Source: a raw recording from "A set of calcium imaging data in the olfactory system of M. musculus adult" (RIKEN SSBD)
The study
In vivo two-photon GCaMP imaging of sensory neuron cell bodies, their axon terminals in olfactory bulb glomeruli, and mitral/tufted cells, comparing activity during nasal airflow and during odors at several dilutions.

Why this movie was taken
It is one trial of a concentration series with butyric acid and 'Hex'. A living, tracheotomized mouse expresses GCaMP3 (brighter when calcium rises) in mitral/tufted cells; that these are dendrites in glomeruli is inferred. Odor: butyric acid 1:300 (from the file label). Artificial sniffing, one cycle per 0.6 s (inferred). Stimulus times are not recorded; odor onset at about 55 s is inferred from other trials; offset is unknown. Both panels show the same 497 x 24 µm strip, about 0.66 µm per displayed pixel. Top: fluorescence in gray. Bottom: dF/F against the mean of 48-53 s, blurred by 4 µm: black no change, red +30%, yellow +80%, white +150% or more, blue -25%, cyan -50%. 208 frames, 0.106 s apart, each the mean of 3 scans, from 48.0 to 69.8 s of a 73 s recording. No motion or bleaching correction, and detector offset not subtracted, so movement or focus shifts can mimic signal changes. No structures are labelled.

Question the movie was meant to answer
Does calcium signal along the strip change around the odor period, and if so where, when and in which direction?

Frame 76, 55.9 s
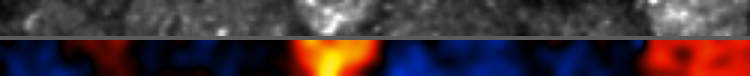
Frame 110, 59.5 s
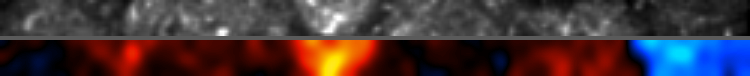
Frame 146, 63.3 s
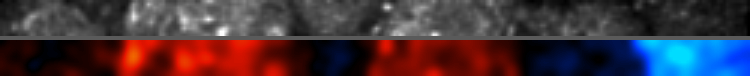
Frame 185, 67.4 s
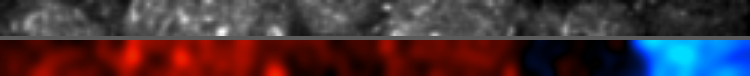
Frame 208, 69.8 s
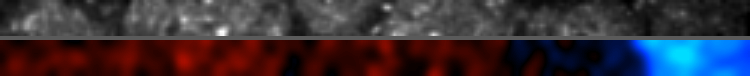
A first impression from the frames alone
Two interleaved groups of glomeruli swap sign between the odor and post-odor periods. Seen: from about 57 s the dim neighbour is mildly raised on its cycle peaks, with the strongly driven responder, while the central domain is mostly low and the second flat or slightly low. After about 61.7 s the second and central domains are raised, while the responder dips slightly below baseline (about 62-64 s) and the dim neighbour stays near or just below baseline through most later sampled frames. The switch is sharp at the border between the central domain and its dim neighbour. The notes describe these domains singly, not as two opposed groups. Inference: the groups may be coupled by mutual inhibition through short-axon, periglomerular or granule cells, so that when one loses drive the other is released. Separate sensory on and off timing could also produce it.

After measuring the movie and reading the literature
Offset brightening is real; two opposed groups are not
After butyric acid stopped, two patches of mouse olfactory bulb (probably glomeruli) brightened for seconds in both trials examined, but the two-sided swap with their neighbors appeared in only one of five trials, so fixed opposed groups are not supported.

No test of cause was possible: there is no input imaging, manipulation, stimulus record or true repeat, and all five trials come from one mouse.

The reader proposed that glomeruli responding to butyric acid 1:300 form two groups, a strongly driven responder with its dim neighbour and a second with a central domain, that exchange sign when odor ends.

As a direction of change the pattern is there in this movie: from odor to early post-odor, 4 of 4 domains move as described. The second and central domains rise to +25.5% and +19.7%, in all 13 cycles and all pixels, with larger sniff-locked modulation and no lateral shift. Averaging and blur cannot make that.

The undershoots are weak. The responder returns to baseline (z -0.2). The neighbour is at baseline until about 64 s, then uniformly slightly low, z -1.3; the size falls from about -4% to -1.3% if the last two seconds before odor serve as baseline, so drift may explain it. At odor onset it drops together with the central domain.

The other movies decide: the swap appears in 0 of 4. At butyric acid 1:2700 the second and central domains rise again, but the neighbour rises with them. In 3 of 3 'Hex' trials the central domain falls after odor while the responder and second domain rise, so supposed opponents go together. Second-central correlation drops from 0.90 and 0.86 to 0.04-0.15. High correlations carry little weight: |r| exceeds 0.8 in 27% of within-trial pairs and 25% of pairs from different trials, which cannot be coupled.

Against my reading, the second-central pairing and responder-central opposition hold in both butyric trials, so odor-specific inhibition with rebound remains possible. The 'Hex' rise of the second domain begins during the odor, so it is not a pure off-response.

The best explanation, about 85%, is that each domain follows its own odor-dependent sequence, and the groups are a coincidence in one trial. Whether the rises come from sensory axons, clearing odor or release from inhibition is untested.

The record contains no paper text, and the source paper was not found. The nearest paper opened, PMC8059884, describes odor-specific suppressed, facilitating and prolonged responses at M/T dendrites; OFF responses are known in juxtaglomerular cells (PMC3578271), and M/T responses to concentration decrements in PMC6397952. What remains is a well-measured example of a known kind.

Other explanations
1) Mutual inhibition between two fixed groups: about 5%. For: 4 of 4 directions in Bua300. Against: 0 of 4 other trials; responder dip absent; neighbour undershoot weak; in 3 of 3 'Hex' trials the second domain and responder rise together after odor.
2) Odor-specific, one-way inhibition of the central domain by the responder or other butyric-driven glomeruli, with rebound: about 30%, compatible with the best explanation. For: central suppressed then raised in 2 of 2 butyric trials. Against: in Bua300 suppression wanes to about 0 before the responder stops; offset order unresolved (half times 61.2-61.7 s with 0.6 s smoothing). Not testable without manipulation.
3) Sensory-input timing or slow odor clearance: about 40%, also compatible. For: slow 'Hex' tails; PMC8059884 finds M/T suppression mirrored in glutamate input. Against: nothing direct; not testable without input imaging.
4) Movement, focus, bleaching or drift: under 5% for second and central rises (opposite signs at once, no shift, larger sniff-locked modulation, gray 7 to 19% and 10 to 20%); about 60% for the neighbour's late dip.
5) Still-frame sampling of sniff phase: adds to the neighbour's description (gray cycle max/min +32/-5 in odor, +2/-21 late).

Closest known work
Nearest: PMC8059884 (passages opened): glutamate and calcium on mouse M/T dendrites. Same: glomerulus- and odor-specific suppressed, facilitating and prolonged responses that differ between odors. Differs: input imaged, and M/T suppression nearly always accompanied by suppressed glutamate; no swapping groups in the passages read. Left as new here: only a particular example, suppression then seconds-long post-odor rise in one domain for butyric acid and excitation then suppression for 'Hex'.
PMC3578271 (passages opened): OFF and INHIBITED juxtaglomerular neurons, offset verified with three stimulus durations. Same: calcium rise at offset. Differs: not M/T tufts.
PMC6397952 (passages opened): M/T cells selective for concentration increments or decrements. Differs: spikes, single-sniff steps.
PMC3610170 (passages opened): apparent offset responses from sniff bursts in awake mice. Here the cycle is fixed at 0.600 s.
PMC11908152 (passages opened): M/T glomerular suppression grows with population excitation; no offset passages matched.
PMC6367436 (passages opened): strong lateral inhibition from about 5% of surrounding glomeruli.
PMC8127944 (passages opened): cites inhibition-induced rebound in tufted cells.
PMC4219419 (opened, no match).

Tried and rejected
Image shift: none in the main movie. Saturation, duplicate frames: negligible. Display scaling: gain differs, shape agrees. Baseline choice: neighbour's late dip -3.6, -4.1, -1.3, -3.0% for four baselines; responder early +0.7, -1.5, -2.2, -0.8%. Cross-trial correlation null: high |r| is no more informative than chance. Offset order: unresolved.
Processing: averaging 3 scans (0.106 s) resolves the 0.6 s cycle, and the 4 um blur is far narrower than the domains, so neither could create the second and central rises. The excerpt stops at 69.8 s and the baseline window is 48-53 s, so small late dips are sensitive to drift; neuropil bleed and axial focus could bias small changes.

